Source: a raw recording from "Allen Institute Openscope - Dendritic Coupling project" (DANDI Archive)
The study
Awake head-fixed mice, free to run on a wheel, watch Gabor-patch sequences and natural movies whose patterns are violated in later sessions. Two depths of visual cortex are imaged together to test whether coupling between apical dendrites and cell bodies depends on how well visual input matches predictions.

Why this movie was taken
It is one of many recordings, not selected for what it shows, and may be uneventful. Female mouse 621602 (Rbp4-Cre;Camk2a-tTA;Ai93, 161 days), posteromedial visual area; layer 5 pyramidal neurons express GCaMP6f, brighter when calcium rises with activity. Left panel: nominal depth 16 µm, aimed at apical dendrites. Right: 305 µm, aimed at cell bodies. A bright cell can ghost at the same spot in the other panel (crosstalk). Blank screen 0 to 9.9 s, then regular Gabor sequences (four 0.3 s images plus 0.3 s blank, every 1.5 s; 'rotate' block) to the end, without violations. Recorded wheel speed is near zero except small values at about 19 to 28 s. 160 frames over 42.55 s, each averaging three raw frames (11.2 Hz), so about 0.27 s apart. Motion-corrected and denoised by the authors; contrast fixed separately per panel, gamma 0.7; scale not recorded.

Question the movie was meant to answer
How does calcium activity in each plane behave during blank screen, Gabor sequences and running, and are the planes related?

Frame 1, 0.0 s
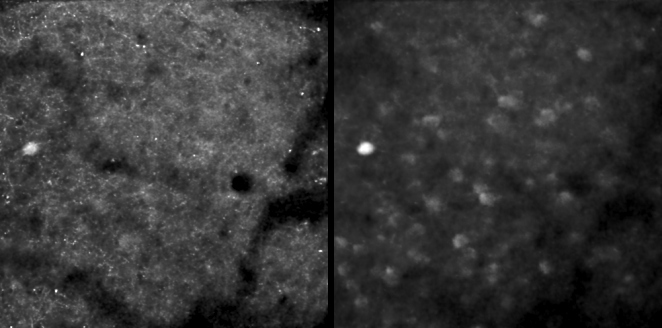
Layer 5 pyramidal neurons span the cortical depth. Their cell bodies lie deep and integrate input into output spikes, while each apical dendrite climbs to a tuft near the pia, where feedback from other areas largely arrives. Work elsewhere shows that back-propagating spikes, dendritic calcium spikes and synaptic NMDA-receptor currents can all raise dendritic calcium, so tuft and soma may act together or partly independently. The experiment asks whether visual predictability changes that coupling; this stretch provides a baseline of blank screen followed by regular Gabor sequences.

In the superficial plane, GCaMP6f fills a dense mesh of fine processes and bright puncta, probably tuft branches, some cut across. Dark branching bands and a round hole interrupt it, most likely blood vessels. The deeper plane holds scattered, mostly dim somata, consistent with low resting calcium while the mouse sits still before a blank screen. One soma is far brighter; it could be firing, or simply have high indicator expression or chronically raised calcium, and a single frame cannot separate these. The soma-shaped spot at the same place in the superficial plane is probably its crosstalk ghost, not a dendrite. No process can be traced from one plane to the other, so matching a tuft to its soma will not be direct.

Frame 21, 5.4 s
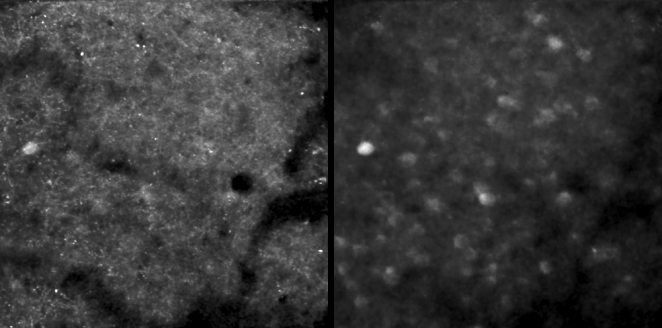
Layer 5 neurons are spontaneously active with the screen still blank and the wheel nearly still. A few somata take turns: one in the lower part of the deeper plane peaks by 0.5 to 0.8 s, and a central one peaks near 1.9 s, dims, then rises again from about 3.2 to 4.5 s as two others join briefly. Each rise subsides within about a second or two, as expected for GCaMP6f reporting short spike bursts, probably driven by ongoing cortical input. The brightest soma is not constant: it loses roughly a fifth of its signal over these five seconds. Slow clearance after earlier firing fits this better than high expression alone.

In the superficial plane, one elongated segment near an edge lights up at 1.3 s and again at 2.7 s, and others elsewhere at 3.5 s, then fade. These are probably tuft branches carrying back-propagating or local dendritic calcium signals. The 3.5 s segments coincide with several active somata, but one coincidence without a traced connection does not show coupling. Soma-shaped spots that brighten directly over active somata are probably crosstalk and must not be counted as dendritic events.

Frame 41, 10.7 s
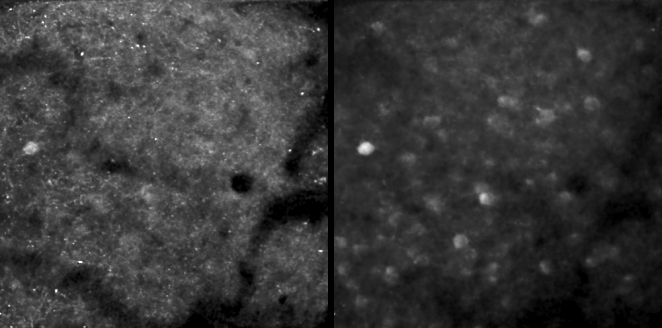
Layer 5 neurons keep firing one after another rather than as a population. As the cell active at 5.4 s falls quiet, its neighbour brightens sharply at 6.2 s along with a short process, probably a proximal dendrite invaded by back-propagating spikes. About two thirds of that rise is gone by 7.2 s, but the soma stays above its earlier level through 10.7 s, suggesting weaker firing or slow clearance. Another soma fires at 8.0 s and the central neuron again from 8.3 s.

The main dendritic event comes at 6.4 to 7.0 s. A soma low in the deeper plane bursts, peaking at 7.0 s, and several thin superficial segments, one beginning beside its crosstalk ghost at 6.4 s and others strung out to one side, light up together at 6.7 s and fade by 7.2 to 7.5 s. Their thin shape and lateral spread rule out a soma ghost. The shared timing makes this a good candidate for one neuron's soma and tuft firing together, although shared input could do the same and no trunk is visible.

Gabors begin at about 9.9 s, but no widespread response is visible by 10.7 s. A lower soma is already bright at 9.9 s and then dims; its timing is too close to onset to call it visually driven.

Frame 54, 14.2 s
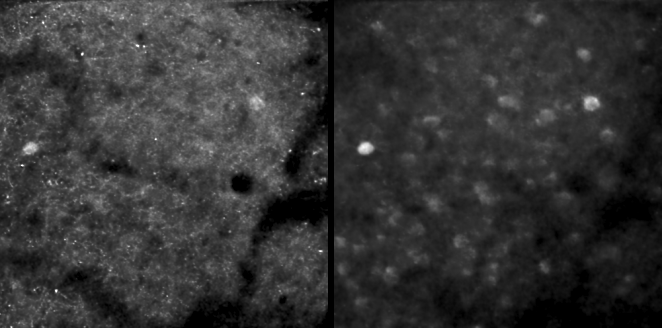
Layer 5 neurons keep firing sparsely through the first few Gabor sequences, with no shared population response. The central soma that was still bright at 10.7 s fades smoothly to near its neighbour's level by about 13 s, which favours tapering firing or slow calcium clearance over a new burst. A small soma above it rises faintly at 12.3 s. At 12.8 to 13.1 s another soma flashes intensely along with a thin process, then loses most of its signal by 13.6 s, probably a brief burst cleared quickly. A different neuron then brightens at 14.2 s.

Both bright cells appear at matching spots in the superficial plane only while active. This is what crosstalk predicts, so it is not evidence of tuft coupling; the tuft mesh shows no comparable event of its own.

The flash is already more than half grown in the 12.8 s frame, about when the third sequence starts (12.9 s), which leaves little time for a visual response. The same soma skipped the first two sequences and gave a smaller rise at 8.6 s, before any Gabor. Both facts argue for spontaneous firing.

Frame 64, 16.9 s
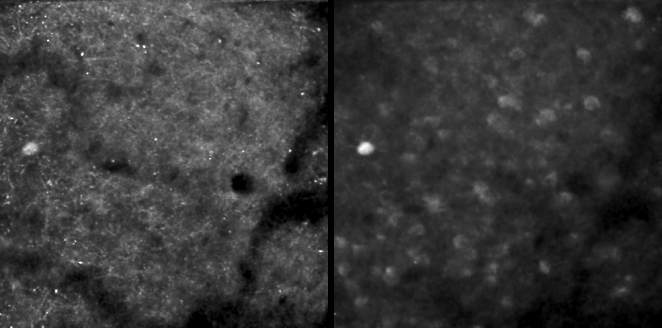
Layer 5 neurons continue to fire in turn, still without a shared response to the Gabors. The soma that lit up at 14.2 s stays bright at 14.7 s, then falls steadily to a low level by about 16.1 s. This slower decline than the 13.1 s flash suggests a longer spike train that tapers off, or slower calcium clearance. Its superficial counterpart fades in step, reinforcing the crosstalk reading.

Meanwhile, a lower neuron brightens briefly at 14.7 s and is largely dim again by 15.0 s. A previously inconspicuous cell rises at 16.3 s and has weakened by 16.9 s, when another near the opposite edge of the deep plane brightens. The first two fall about 0.3 to 0.4 s into successive sequences, but they are different cells with no repeat across both, so visual driving remains unproven.

A few superficial puncta flicker, but the tuft mesh shows no clear extended branch event, leaving these somatic bursts without an identifiable dendritic partner here.

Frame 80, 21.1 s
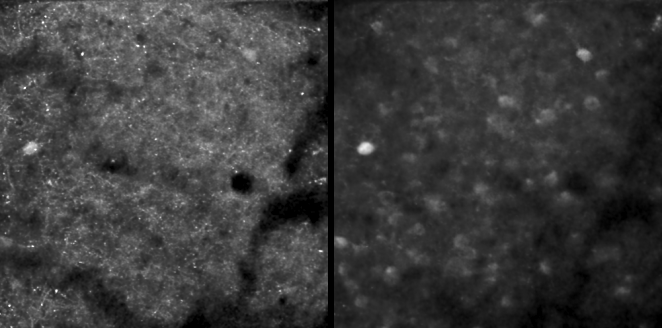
A tuft dendrite now produces the clearest superficial event so far. Long, thin segments near one edge of the plane begin to brighten at 19.8 s, light up strongly along their length at 20.3 s, and are nearly dark by 21.1 s. Their shape rules out a soma ghost. Signal spread over such a length suggests a dendritic calcium spike or strong back-propagating spikes more than one local synaptic input, though whether the segments share a parent cell is unclear. A soma at the deep plane's edge, lying laterally close to the arching segment, starts in the same frames, peaks at the same 20.3 s and declines with it. This is a good candidate pair, but a second soma far away also fires then, and no trunk is visible.

Other somata fire in turn. One bursts by 18.2 to 18.5 s and declines slowly; others brighten at 19.0 and 19.8 s. The strongest have superficial counterparts, as crosstalk predicts.

Slight wheel movement starts near 19 s. Events become more frequent in both planes, and by 20.6 to 21.1 s the diffuse signal between cells rises too, most in the tuft plane. Arousal may contribute, although the first burst precedes the movement.

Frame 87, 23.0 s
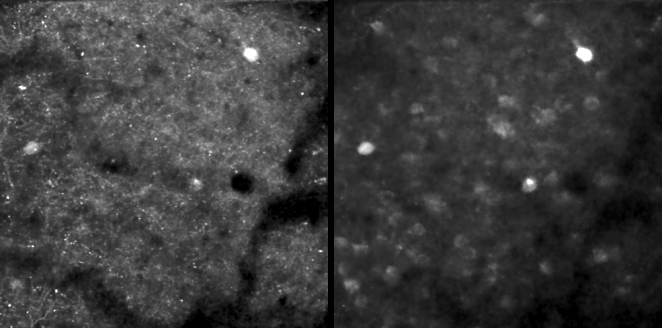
Tuft and somatic activity now build up together during the slight wheel movement. A soma near the deep plane's edge flashes at 21.9 s, and as it declines, a thin superficial segment and several curved ones elsewhere in the tuft plane reach their peak at 22.2 s and fade by 22.7 s. These are probably tuft branches carrying a dendritic calcium signal. The soma starts slightly first, as back-propagation would predict, but the segments are scattered and no connection is traceable, so common input is as likely.

At 22.7 s two well-separated somata burst together. One had been slowly declining, so it has resumed strong firing, and calcium also rises in its proximal process. Both remain bright at 23.0 s, when several others begin to rise. Their superficial counterparts appear in step, as crosstalk predicts.

Shared input, visual drive or arousal could explain this clustering. The diffuse signal between cells also stays above its resting level in both planes, which points to a broad rise in drive rather than to a few cells alone, although slight tissue movement could add to it. The brightest soma takes no part yet and stays level.

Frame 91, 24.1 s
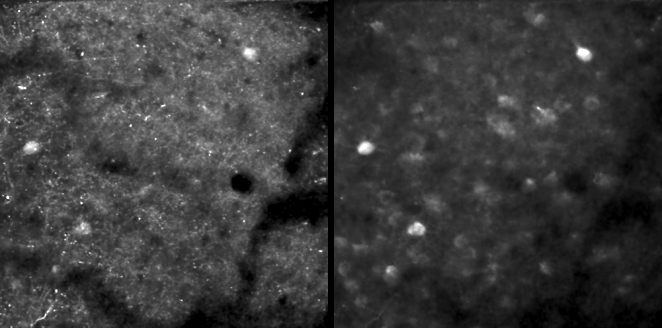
Layer 5 now shows its broadest recruitment so far. After the two neurons that burst at 22.7 s, at least five more somata rise between 23.0 and 23.8 s: two stand out at 23.3 s, just before the next sequence's stated onset (about 23.4 s), weaker ones join them, and two lower neurons fire at 23.5 to 23.8 s. The central soma of the first pair has lost more than half its signal by 23.5 s, while its partner stays bright and declines slowly. Because the rises straddle stimulus onset, they do not form a common visual response. The signal between cells is also raised in both planes, so shared drive linked to arousal or the recent wheel movement is a better guess, with some contribution from tissue movement possible.

Tuft calcium rises too: short superficial segments are bright from 23.3 to 24.1 s, and a thin branch near one corner lights up at 24.1 s, probably a back-propagated or local dendritic signal. A faint matching line in the deep plane is probably its crosstalk ghost, so leakage may run both ways. With so many cells active at once, overlap between a dendrite and any one soma says little about a common parent cell.

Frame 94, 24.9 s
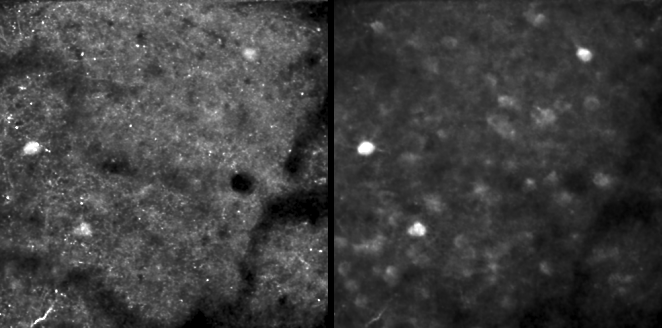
Tuft and somatic calcium stay high, and the brightest soma joins in. That soma, near the plane's edge, holds level until 24.6 s and then jumps at 24.9 s along with its thin processes, probably through back-propagating spikes, so its calcium is not chronically fixed. Its superficial ghost brightens with it. The signal between cells also climbs in both planes at 24.9 s.

The thin superficial branch near the corner rises from 24.1 s and remains bright at 24.9 s, although the short segments elsewhere have begun to fade. It outlasts the 20.3 s event, suggesting repeated dendritic spikes or sustained input instead of one brief transient. The line at the same spot in the deep plane brightens with it, supporting crosstalk from superficial to deep.

One lower neuron dims at 24.4 s, then rises through 24.6 to 24.9 s, indicating separate bursts. The upper soma active since 22.7 s keeps declining. The tuft branch does not follow the lower neuron's dip and recovery, so their earlier overlap is weak evidence for coupling.

The lower neuron's second rise starts before the next onset (about 24.9 s), so that sequence did not trigger it; the brightest soma's jump is too close to onset to judge.

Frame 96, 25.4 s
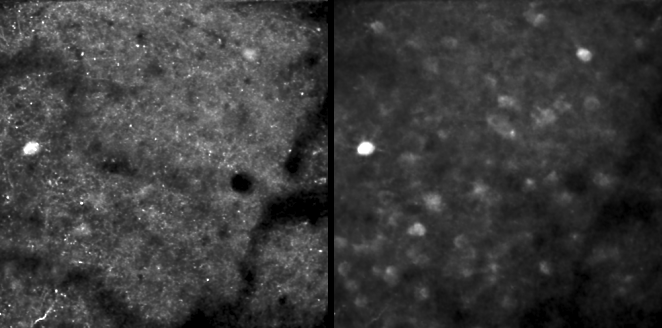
Calcium now peaks across the whole field. At 24.9 to 25.2 s the diffuse signal between cells, mostly out-of-focus dendrites and axons, stands roughly a fifth above its usual level in both planes, and it begins to fall by 25.4 s. Many cells and fine processes rising together suggest a brief surge of shared drive. Brain movement or a change in light passing through blood could also brighten both planes, as happens with calcium-insensitive GFP during locomotion (PMC12119086). The wheel's forward movement had already ended, so this peak is late for a simple running response.

The brightest soma fires strongly, filling the display range at 25.2 s with its thin processes lit, and has just begun to decline at 25.4 s. The lower soma that fired twice loses over half its signal by 25.4 s, and the upper soma also dims. A soma just above the lower one brightens by 25.2 s, as does a fainter cell near the bottom of the deep plane. The peak falls at the start of the sequence begun near 24.9 s, but earlier onsets produced nothing similar.

The corner tuft branch is still bright at 25.2 s and starts to weaken at 25.4 s, about when the field as a whole does.

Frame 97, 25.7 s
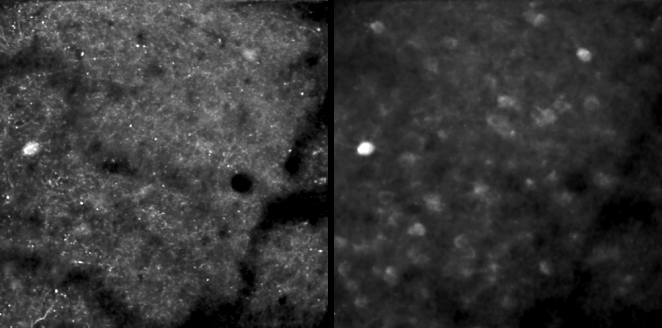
The field-wide surge ends abruptly. Within half a second of its peak the diffuse signal between cells is back to its usual level in both planes, and every recently active soma dims with it. The brightest soma is no longer at the top of the display range, the lower soma is down to about a quarter of its peak, and its superficial ghost almost disappears. The soma just above it and the faint cell near the bottom of the deep plane have nearly returned to rest. The upper soma active since 22.7 s also loses about a third of its remaining signal. No new somatic burst appears.

In the tuft plane, the corner branch halves but can still be traced, consistent with calcium extrusion after its long event.

So many cells falling together suggests that a shared drive has been withdrawn, perhaps as arousal subsides after the wheel movement. A return of the tissue to its former focus, or a change in blood absorption, would also dim both planes at once, so the size of the drop should not be read as calcium alone. The lull falls about 0.8 s into the sequence, so continued Gabors do not keep the population active.

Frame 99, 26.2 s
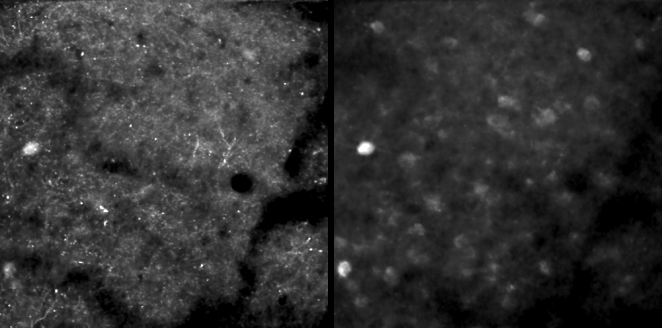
Tuft dendrites and one soma fire almost together, ending the brief lull. A forked superficial branch and a separate segment beside it, both near the round vessel profile, light up by 26.2 s after being inconspicuous at 26.0 s. A cluster of puncta brightens elsewhere in the tuft plane. The forked shape rules out a soma ghost, and calcium along both arms suggests back-propagating spikes or a regenerative dendritic spike more than one local synaptic input.

In the deep plane, an edge soma rises faintly at 26.0 s, then sharply by 26.2 s, and its superficial ghost appears with it. It starts slightly before the branches, but lies far across the field from them, so a shared parent cell is doubtful; common input or chance could explain the timing.

Other somata stay quiet or keep clearing calcium. These rises come at the end of a sequence and its nominal blank, when most cells do not respond. The row of puncta at 25.7 s has faded, so it was brief.

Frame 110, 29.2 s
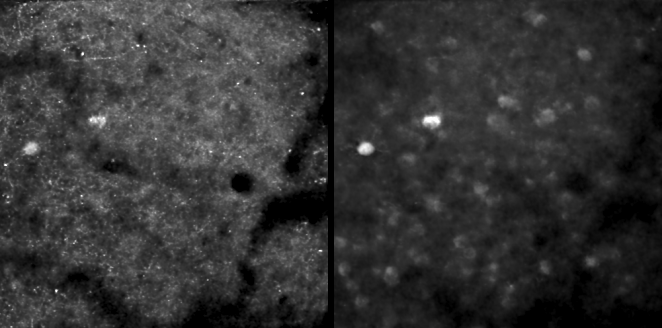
The forked tuft branch, its neighbour and the edge soma rise and fall nearly together, which keeps common drive or coupling open. All peak at 26.5 s; the soma declines somewhat faster, and the branches are nearly gone by 27.3 s, as is the nearby cluster of tuft puncta. The soma lies far across the field, so a shared parent cell remains doubtful.

Several other somata fire within the same second: one next to the brightest cell at 26.5 s, a lower one from 26.5 s, and two upper ones at 27.0 s. Layer 5 is then quiet from 27.8 to 28.4 s, spanning a nominal sequence onset (27.9 s), so these Gabors evoke no visible population response. The diffuse signal between cells has sunk about a tenth below its usual level in both planes, perhaps lower overall drive after the earlier surge, or an optical effect of blood or focus.

By 29.2 s the soma that flashed at 13.1 s is intensely bright again, probably from a strong burst, and its superficial ghost appears with it. It skipped the sequences in between, which argues against regular visual drive. A long, thin tuft branch brightens only slightly, so a link to this cell is weak. The burst falls in the nominal blank, after the reported wheel movement has ended.

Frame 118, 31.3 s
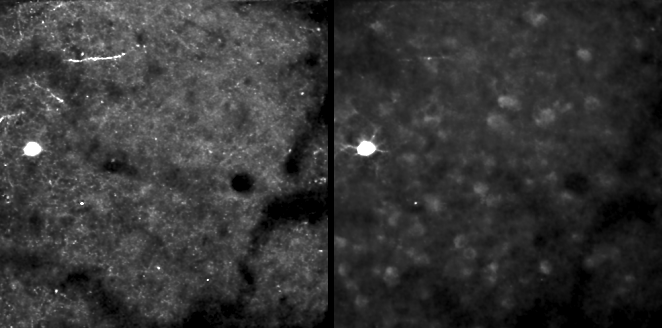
The brightest soma now fires hard a second time, giving one of the movie's better candidates for soma-tuft coupling. It rises from 29.7 to 30.0 s and fills the display range by 30.2 s, as short processes around it light up. These are probably basal or proximal dendrites invaded by back-propagating spikes. The soma's rim, its processes and its superficial ghost dip at about 30.8 s and rise again to a higher level at 31.0 to 31.3 s, so there are two bursts.

The long tuft branch follows the same rhythm: a weak rise at 30.2 to 30.5 s, a dip at 30.8 s, then a strong flare at 31.0 to 31.3 s together with two segments lying laterally near this soma. This fits strong bursts invading the tuft while weaker ones fade on the way, as reported for V1 layer 5 neurons (PMC6974354). Against a fixed pairing, the branch stayed dark during this soma's strong burst at 25 s, and no trunk is visible; shared input remains possible. The cell that burst at 29.2 s has lost most of its signal by 30.0 s, so it is a poor partner.

The flare starts near a sequence onset (30.9 s), yet other somata stay quiet, so visual drive remains unproven.

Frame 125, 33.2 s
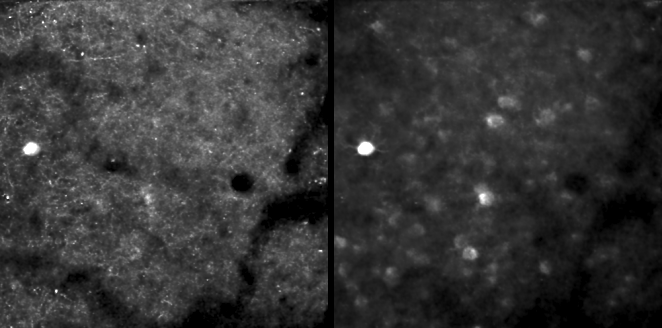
The brightest neuron and its candidate tuft branch quiet down together, which keeps their pairing plausible. Calcium is still high in the soma's short processes and in the long tuft branch at 31.6 s. Both drop by 31.8 s, and the branch is only a faint trace by 33.2 s. The two lateral segments weaken at 31.6 s and fade over the next half second, while another near the plane's edge peaks at 31.6 s. The soma's centre stays saturated, but its rim declines too; its thin processes probably clear calcium faster because of their high surface-to-volume ratio. Shared input ending would look the same.

Short tuft segments near the round vessel and lower in the field light up at 32.1 s and are fading by 32.9 s, with no traceable soma.

Three somata then join in sequence: a central cell rises from 32.4 s, one below it from 32.9 s, and one above by 33.2 s. The central cell's superficial counterpart is probably crosstalk. The first rise begins in the frame of the sequence onset (32.4 s), too early for a clear visual response, and the stagger and the many silent cells argue against a common one.

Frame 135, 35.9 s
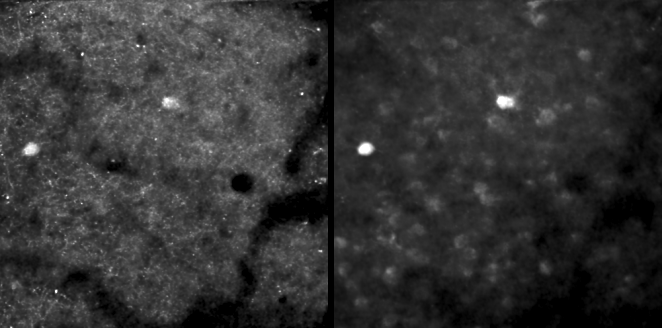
Layer 5 firing falls to a low level, with single cells still taking brief turns before a strong burst. The three somata active at 33.2 s clear calcium in turn: the upper and lower ones are mostly dim by 33.7 s, and the central one is down to about a third by 34.0 s. An edge soma rises at 33.7 to 34.0 s, another cell at 34.3 s, and a cell left of centre at 35.1 to 35.3 s; each then fades. An upper soma, steady and dim until 35.3 s, is intensely bright by 35.9 s with its superficial ghost, so it probably fired a strong spike burst, while a cell at the plane's edge starts to rise. The burst falls within about 0.5 s of sequence onset (35.4 s), but the cell did not respond to the previous one, so visual drive is unproven.

The brightest neuron keeps winding down: its processes fade, and its superficial ghost dims by 35.9 s, exposing a decline its saturated soma hides. Its candidate tuft branch has returned to its resting trace, compatible with coupling but also with independent clearance. No extended tuft event accompanies the new burst.

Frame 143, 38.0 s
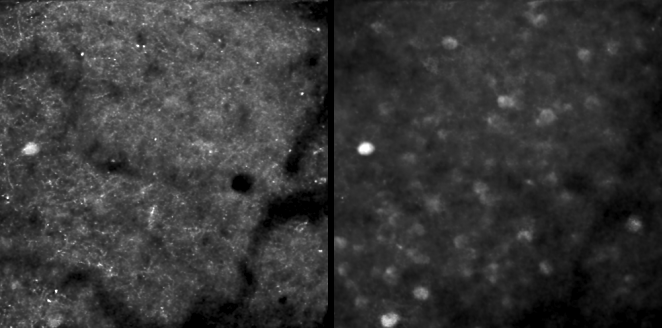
Several layer 5 neurons now fire close together after a quieter spell, the widest somatic recruitment in recent seconds. The upper soma's burst is already clearing by 36.1 s and mostly gone by 36.7 s. Its neighbour rises briefly at 36.1 s, and a cell at the plane's edge is bright from 36.1 to 36.4 s. After a lull, another upper soma fires at 37.2 to 37.5 s and is mostly dim again by 38.0 s, while a neuron at the bottom of the deep plane rises from 37.7 s. By 38.0 s that bottom cell is bright, and at least three others, widely separated, have joined.

Tuft activity rises too: a short segment and a cluster of thin processes and puncta brighten at 38.0 s, probably through back-propagating or local dendritic signals. The bottom soma's superficial counterpart is probably crosstalk, but the segment has no matching soma below it.

Shared input could recruit both compartments, without showing that they belong to the same cells; with several somata starting in the same frame, the segment cannot be assigned to one. The cluster falls late in the sequence begun near 36.9 s, with no reported running, and most somata stay dim, so neither sequence onset nor locomotion readily explains it.

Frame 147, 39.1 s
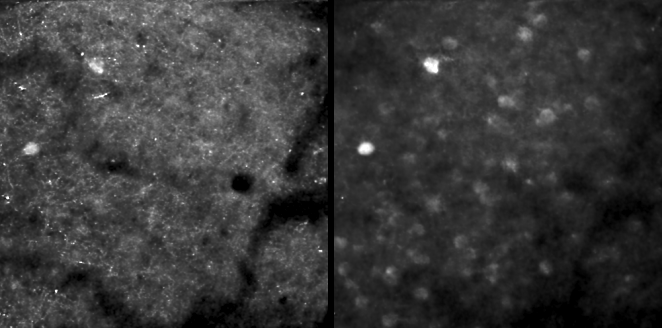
A single layer 5 neuron now fires a strong burst as the 38.0 s cluster dissolves, and tuft segments light up after it. The upper soma is at rest at 38.3 s, bright by 38.5 s and near display saturation by 38.8 s. A thin process beside it brightens too, probably a proximal dendrite invaded by back-propagating spikes.

In the tuft plane, a short segment next to this soma's crosstalk ghost is faint at 38.5 s and strengthens through 39.1 s; another near the plane's edge brightens in parallel. Their thin shape argues against leakage. The soma leads, as back-propagation predicts. However, the same two segments also lit up together at 23 to 25 s and briefly at 33.5 s, when this soma was silent. The pair probably belongs to one dendrite or shares input, but this soma is unlikely to be its parent.

The earlier cluster was brief: its bottom soma falls sharply by 38.3 s, while another low soma peaks at 38.3 s together with the short segment that appeared at 38.0 s. Two other somata rise by 38.8 and 39.1 s. The main burst first shows just after sequence onset (38.4 s), but this cell ignored the other sequences, so visual drive is unproven.

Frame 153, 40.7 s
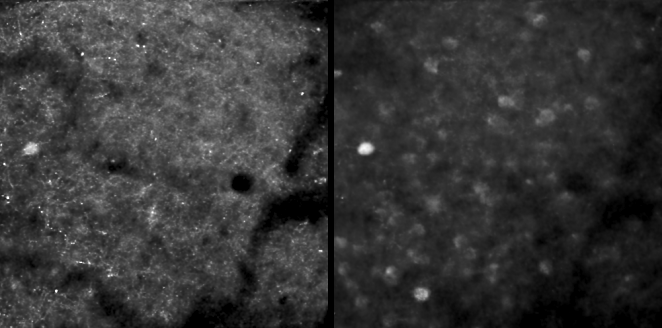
The upper soma winds down from its burst, while the two tuft segments hold their calcium longer. The soma loses most of its signal by about 39.6 to 39.9 s and its superficial ghost fades with it, but the short segment beside that ghost and the one near the plane's edge stay bright until about 39.9 s, the second peaking only at 39.6 s, and are faint by 40.7 s. Thin processes should clear calcium quickly, so this lag adds to the case for a different parent cell.

A central soma peaks briefly at 39.3 s and is nearly back to its resting level by 39.9 s. A soma low in the deep plane then fires by 40.4 s and brightens further by 40.7 s, about half a second into the sequence begun near 39.9 s. The short tuft segment that lit with this same soma at 38.0 to 38.3 s lights with it again, frame for frame. Its position differs from the soma's, so it is not a ghost, and the other cells of the 38.0 s cluster stay quiet. This repeat is the movie's best evidence for a matched soma and tuft branch, though no trunk is traced.

A beaded superficial chain, faint since about 38.3 s, also brightens; its beads could be dendrite or axonal boutons.

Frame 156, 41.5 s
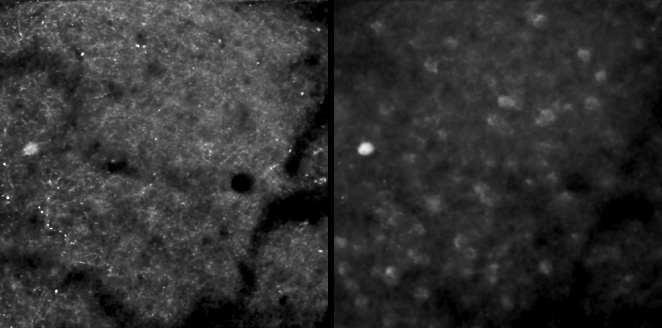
The lower soma stops its strong firing and clears its calcium quickly: its signal falls at 40.9 s, is mostly gone by 41.2 s and is near resting level by 41.5 s. The short tuft segment that lit with it fades over the same frames, so rise and fall now match in both of their shared events, as expected for a common parent cell or strongly shared input. The beaded chain does not follow: it keeps the higher level it reached at 40.7 s and stays bright throughout. It therefore probably belongs to another cell, and its beads could be boutons on a layer 5 axon as well as a dendrite weaving through the plane.

Near the round vessel, a thin superficial branch lights up at 41.2 s and is already weaker at 41.5 s, probably a brief dendritic signal with no soma-shaped match below. A small upper soma rises at 41.2 s and brightens by 41.5 s, but lies some distance from the branch. Both rises begin in the nominal blank, before the next onset (about 41.4 s), so that sequence did not trigger them.

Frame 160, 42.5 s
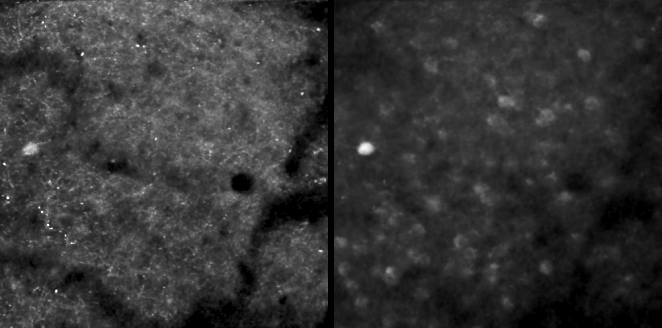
Layer 5 neurons end the movie still passing activity from cell to cell. The small upper soma that brightened at 41.5 s is almost dark by 41.7 s, consistent with a brief burst and fast calcium clearance. A different soma, just above the central bright one, rises at 42.0 s, peaks at 42.3 s and weakens by 42.5 s; a cell near the bottom of the deep plane does the same more faintly. Both rise during the sequence begun near 41.4 s, but most somata stay unchanged, so visual drive remains unproven. The diffuse signal between cells dips by about a seventh in both planes at 41.7 to 42.0 s and then recovers, either a lapse in shared drive or a small focus change.

In the tuft plane, the thin branch near the round vessel fades, while the beaded chain is at its brightest in the last frames, following neither soma.

Overall, sparse firing continues through blank screen and Gabors with no visible response locked to the sequences. Activity rises in both planes around the slight wheel movement, ending in a field-wide surge near 25 s. A few tuft events match somatic bursts, one of them twice, but crosstalk and untraced trunks leave true soma-tuft coupling unproven here.

